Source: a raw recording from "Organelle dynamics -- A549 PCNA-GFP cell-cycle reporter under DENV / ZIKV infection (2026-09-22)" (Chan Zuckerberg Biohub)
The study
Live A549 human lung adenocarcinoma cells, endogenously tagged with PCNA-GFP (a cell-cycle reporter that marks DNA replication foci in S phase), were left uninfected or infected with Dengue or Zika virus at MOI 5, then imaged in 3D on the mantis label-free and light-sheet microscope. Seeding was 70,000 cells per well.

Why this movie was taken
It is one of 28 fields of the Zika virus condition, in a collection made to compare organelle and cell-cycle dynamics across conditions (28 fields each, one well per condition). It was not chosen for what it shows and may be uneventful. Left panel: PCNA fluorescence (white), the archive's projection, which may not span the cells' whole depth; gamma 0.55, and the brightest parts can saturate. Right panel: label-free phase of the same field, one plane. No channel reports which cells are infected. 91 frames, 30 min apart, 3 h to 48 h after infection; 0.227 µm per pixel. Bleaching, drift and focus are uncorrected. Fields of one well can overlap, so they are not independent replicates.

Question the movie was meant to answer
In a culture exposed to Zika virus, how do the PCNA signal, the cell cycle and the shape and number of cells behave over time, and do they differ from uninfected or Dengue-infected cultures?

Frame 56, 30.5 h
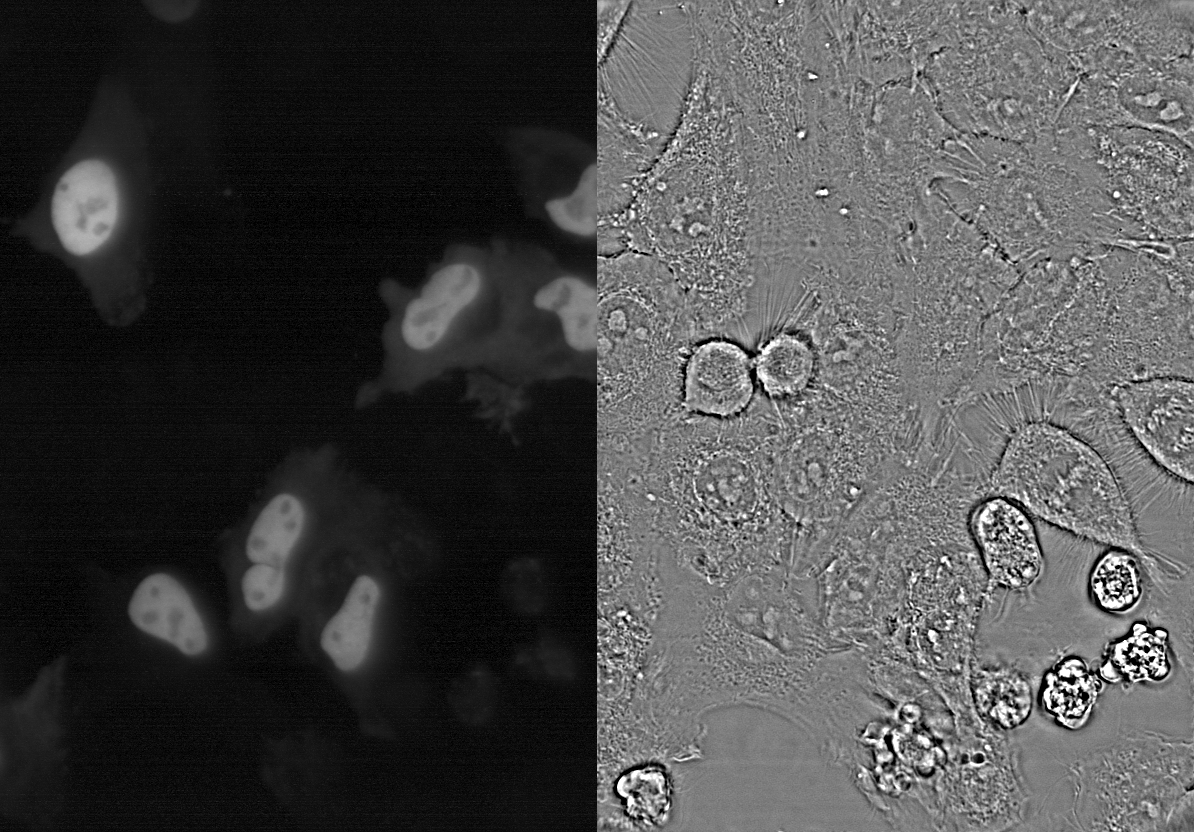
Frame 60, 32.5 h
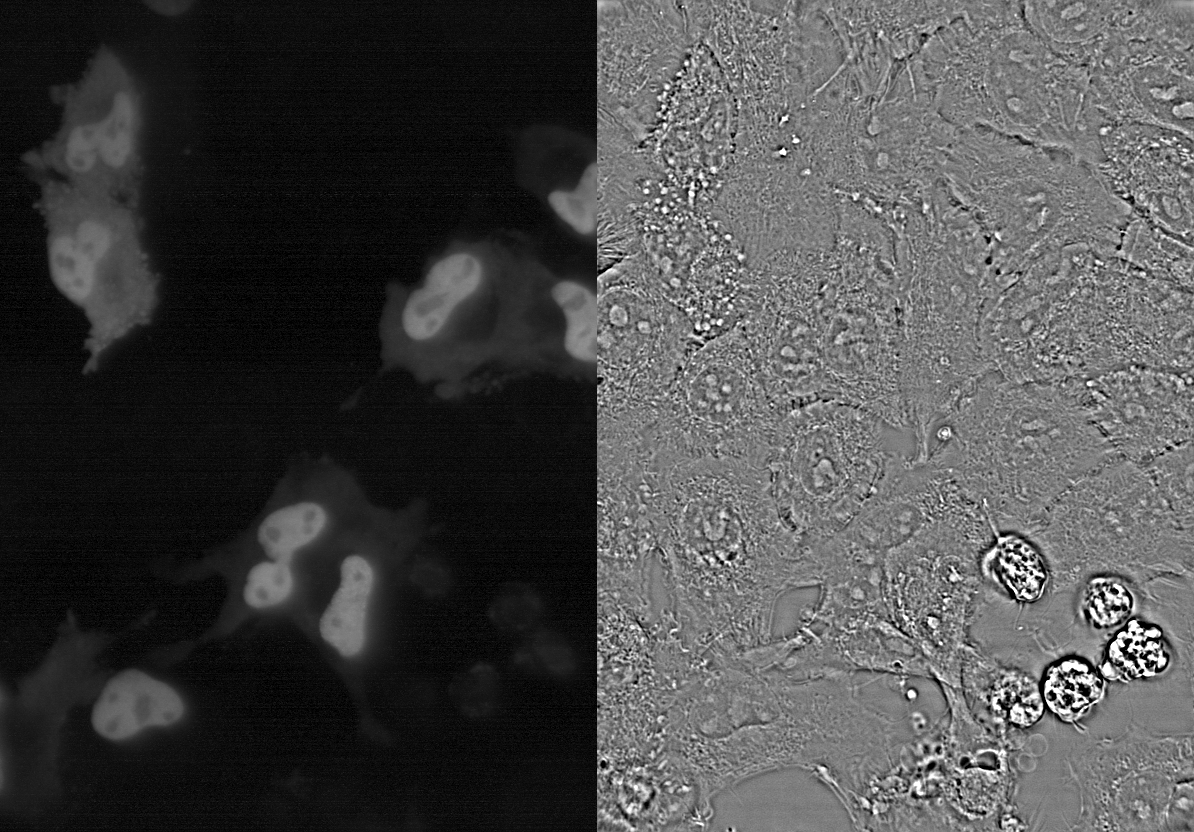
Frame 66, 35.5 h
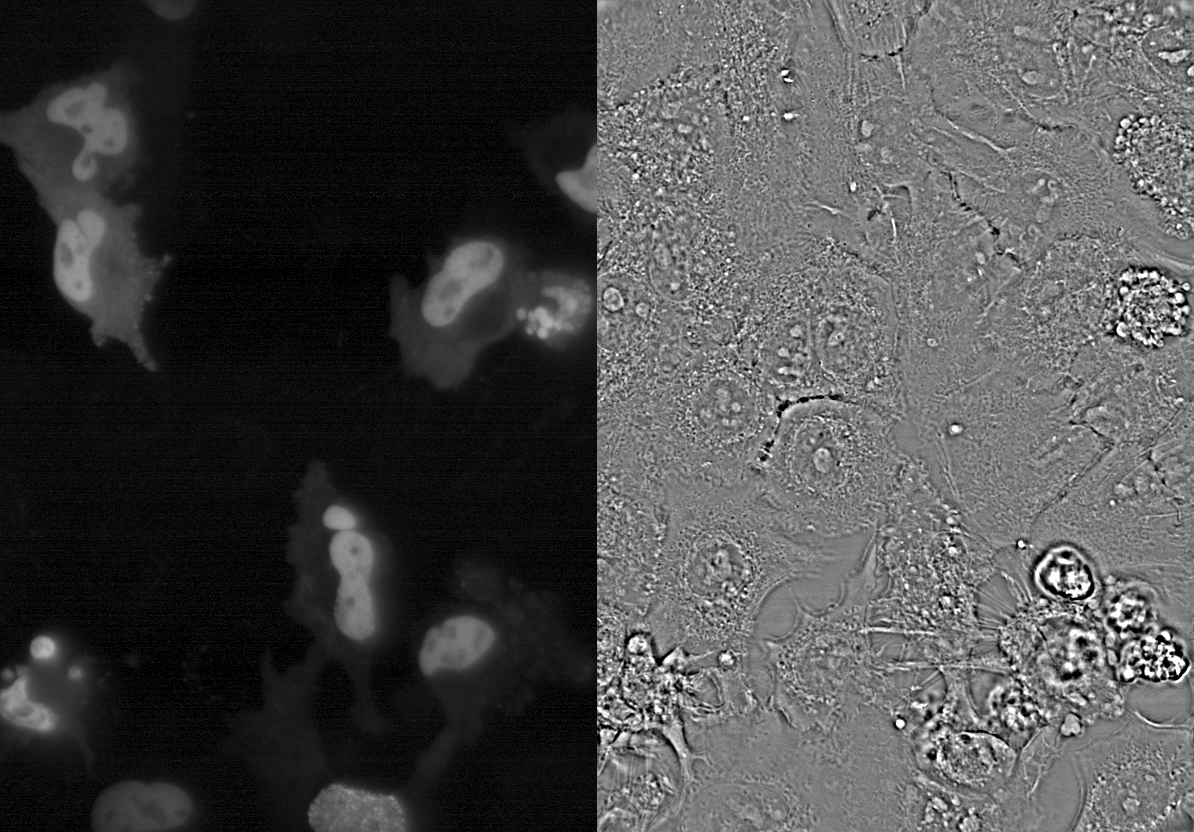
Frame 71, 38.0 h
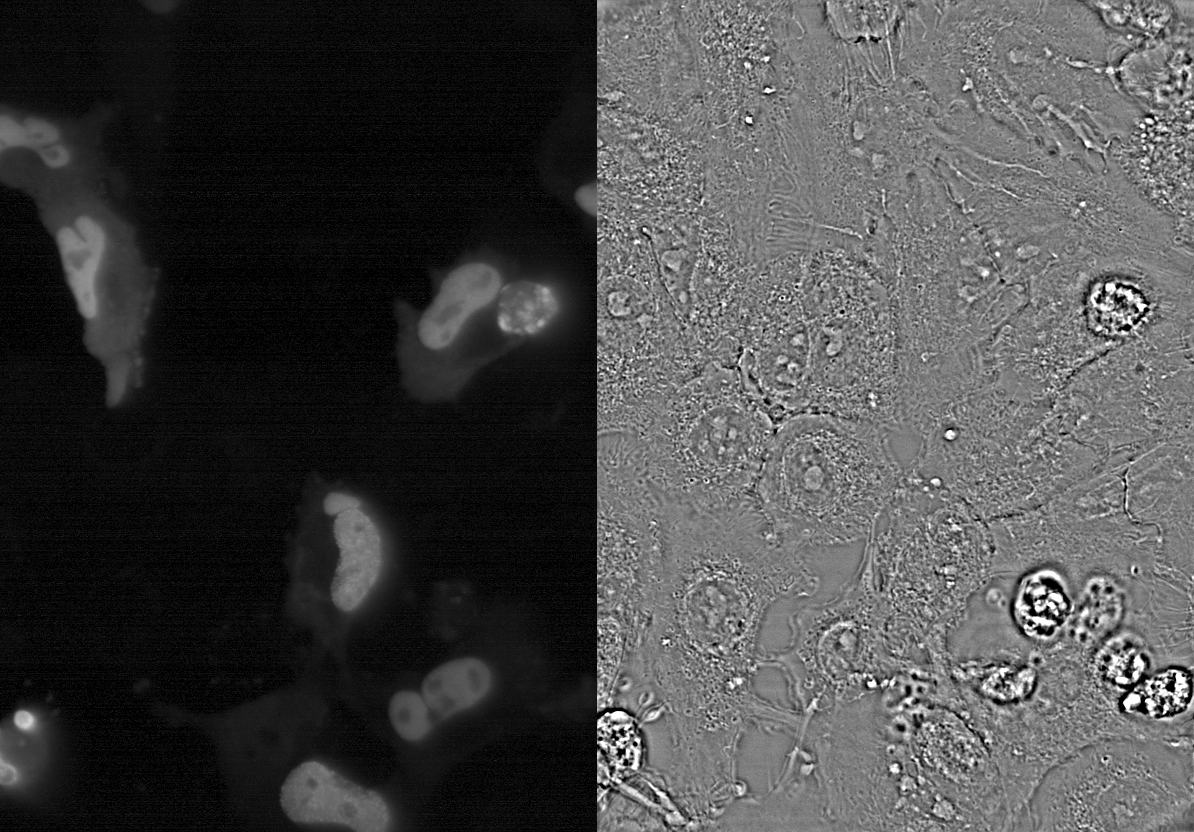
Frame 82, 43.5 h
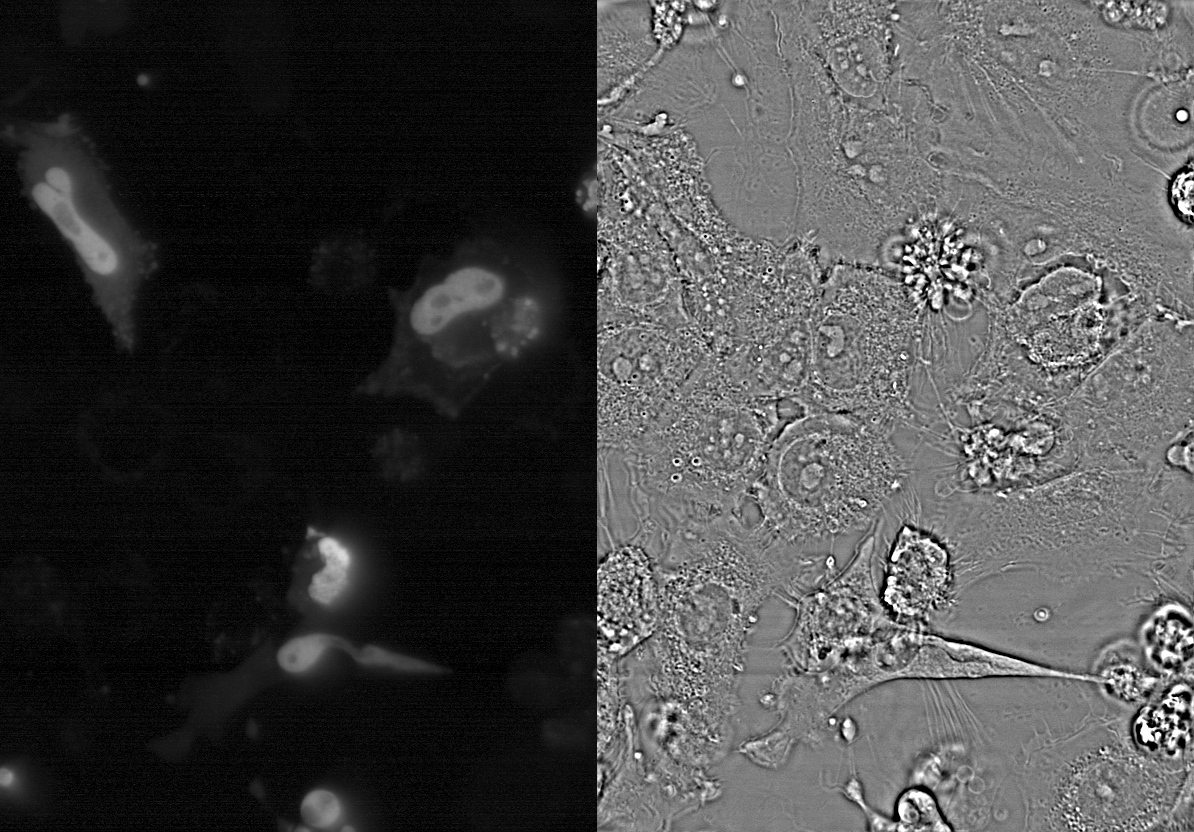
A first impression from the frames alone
A PCNA-poor, granular zone bends the nucleus into a crescent before the cell collapses. Seen: in two labelled cells the nucleus curves around a zone that excludes PCNA but is granular in phase. Both cells then contract, and their PCNA becomes lumpy or compact. Established: Zika reorganises ER into compartments beside the nucleus and can cause vacuolation in some cells. Inference: the exclusion of soluble PCNA could be a label-free sign of a viral replication compartment, giving an infection readout where no infection channel exists. Stress vacuolation, a collapsed Golgi/centrosome region or ordinary pre-apoptotic contraction could also explain it. Two cells are few.

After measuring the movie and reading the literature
Some nuclei bend around a zone before death
In a Zika-exposed culture, five picked lung cells had a curved nucleus beside a distinct zone and later collapsed or contracted; two were curved 5-6 hours beforehand, which resembles published Zika-infected cells, but nothing in these movies shows which cells are infected.

First, what is missing. Nothing marks infection, ER, Golgi or centrosome, and my attempts to compare frequencies with uninfected cells failed technically. Whether the zones are viral, and whether they bend the nucleus, is untested.

The first reader described two labelled cells whose nuclei curve round a PCNA-poor granular zone before collapse. Curvature, a darker area and later contraction are visible in 2 of 2; a clear lead time in 1 of 2. The first is cut by the field edge: two bridged lobes surround a darker area at 33-34.5 h, form a broken ring at 35 h and fragment at once, beside a rounded body that may be overlying it. The second has a shallow concave face from about 36.5 h and contracts at 42-43.5 h. Its zone is about half to two thirds as bright as the outer rim in line profiles, but a disc measure found no deficit and its phase grain is not zone-specific.

Three more cells were picked in two other fields of the same Zika well. In C_4_0056 one oval nucleus becomes a crescent by about 22 h as grain compacts into a disc, and the cell dies at 27.5 h; a second has a measurably grainier disc, but bends clearly only about an hour before blebbing, and its disc is not PCNA-poor by measurement. In C_4_0119 a rimmed zone appears with contraction. So 2 of 5 picked cells bend hours before collapse. I saw no clear counterpart in two uninfected movies or one dengue movie, sampled unblinded. Automatic screens were mixed: two showed little or no Zika excess, and one leaned toward late Zika fields with one uninfected exception; all have segmentation errors. Lobed nuclei occur from the first frame. The projection and single phase plane could exaggerate the dim zone or merge overlapping nuclei, but are unlikely to make the lasting crescent.

The literature already describes the geometry: in Zika-infected SNB19 cells the compartment lies beside a nucleus "typically distorted into a concave 'bean-like' shape" (PMC8699624), and in A549 the replication vesicles gather on one side of the nucleus (PMC13288479). Live ER imaging has followed such compartments forming (PMC10754076).

I therefore call the observation partly confirmed and its viral meaning undecided, though it is the likeliest single reading. Compacted Golgi/centrosome, cell overlap and pre-death shrinkage remain open. What is left as new is a marker-free lead time of about 5-6 h in two cells, which needs staining and blind scoring.

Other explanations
Probabilities for the 2 named cells; with the leading reading at 35% they sum to 100%.

1. Ordinary Golgi/centrosome region compacted by stress or crowding, not virus-specific: 25%. For: dim granular juxtanuclear areas are normal cell geography. Against: no progressive disc was noticed in the uninfected frames examined, unblinded.

2. Overlying, pressed-in or engulfed neighbour or corpse, or overlap in projection: 20%, higher for cell 1. For: a rounded body beside cell 1; a two-lobed nucleus crosses cell 2 at f64-66; most cells are unlabelled and look dark. Against: in cell A the disc forms from the cell's own grain.

3. Pre-death contraction alone: 20%. For: cell 1's ring comes within 1 h of collapse; the C_4_0119 zone appears with contraction; cell B bends about 1 h before blebbing. Against: cell 2 and cell A curve about 5-6 h earlier while spread.

Contributing to any: pre-existing lobed nuclei, present at 3 h in the main movie and in controls, so curvature alone is not an infection sign.

Projection: the fluorescence is the archive's projection, which may not span the cell's depth, and phase is one plane. This could produce or exaggerate the dim zone, fuse overlapping nuclei (the cap), and explain grain lying over the nucleus. It is unlikely to create the crescent of cell A, which persists over about 10 frames with matching nucleoli in phase. Gamma compresses contrast and does not create the shapes. No time averaging is stated in the record.

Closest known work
Nearest: PMC8699624 (opened). Zika in SNB19 cells condenses ER into a single compartment beside the nucleus (23% of infected cells at 12 h, 79% at 24 h), and the nucleus is typically distorted into a concave 'bean-like' shape; DENV2 does so later (48 h). Same: geometry and rough timing. Differs: astrocytoma cells, viral and ER markers; no tracking to death in the passages read.

PMC13288479 (opened): in A549, Zika and West Nile replication vesicles cluster on one side of the nucleus at the MTOC; aggresome formation delays death. Same: cell line, virus, one-sided compartment. Differs: immunostained cells; no nuclear curvature found in the passages read.

PMC13517270 (opened): toroidal juxtanuclear Zika compartment around the centrosome; NS3 suffices for a similar structure. Differs: stained SNB-19 and other cells.

PMC10754076 (opened): live super-resolution of ER clusters merging into perinuclear compartments in HeLa. Differs: ER label; no link to death in the passages read.

PMC10766649 (opened): SUN2 in flavivirus replication; no passage on nuclear shape was returned by my terms.

PMC11166935 (not opened, abstract): label-free organelle dynamics in SARS-CoV-2. PMC5340982: not in the collection, untested.

Left as new: only the live, marker-free timing from bend to collapse in A549, seen in 2 cells.

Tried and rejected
Frequency of concave nuclei. Screen 1: solidity <0.9 was as common in uninfected (0.53-0.71 of nucleus-frames per period) as in Zika (0.20-0.69); against enrichment, but merged nuclei and S-phase foci spoil it. Screen 2, concave nuclei with a PCNA-dim side: 72 of 1289 Zika nucleus-frames, 42 of 1197 uninfected, 8 of 277 dengue; median zone/ring ratio was near 1 or above in most periods of all conditions. No useful difference; frames are not independent and the gallery shows many false hits. Screen 3 (texture and contrast filters), fraction with pit/area >0.1 at frames 1-30, 31-60, 61-91: main 0.08, 0.11, 0.36; C_4_0119 0.00, 0.25, 0.16; C_4_0056 0.00, 0.08, 0.30; dengue 0.00, 0.00, 0.10; uninfected C_2_0003 0.00, 0.00, 0.03; uninfected C_2_0134 0.12, 0.26, 0.03. The C_2_0134 values are against; its gallery is mostly misread bright cytoplasm. Zika hits also include dying, lobed and misread cells. No screen proves or excludes enrichment.

A systematic search for PCNA dips returned no output and counts for nothing. Tracking of cell A failed (only f50 returned), so its timing and its dim zone are by eye.

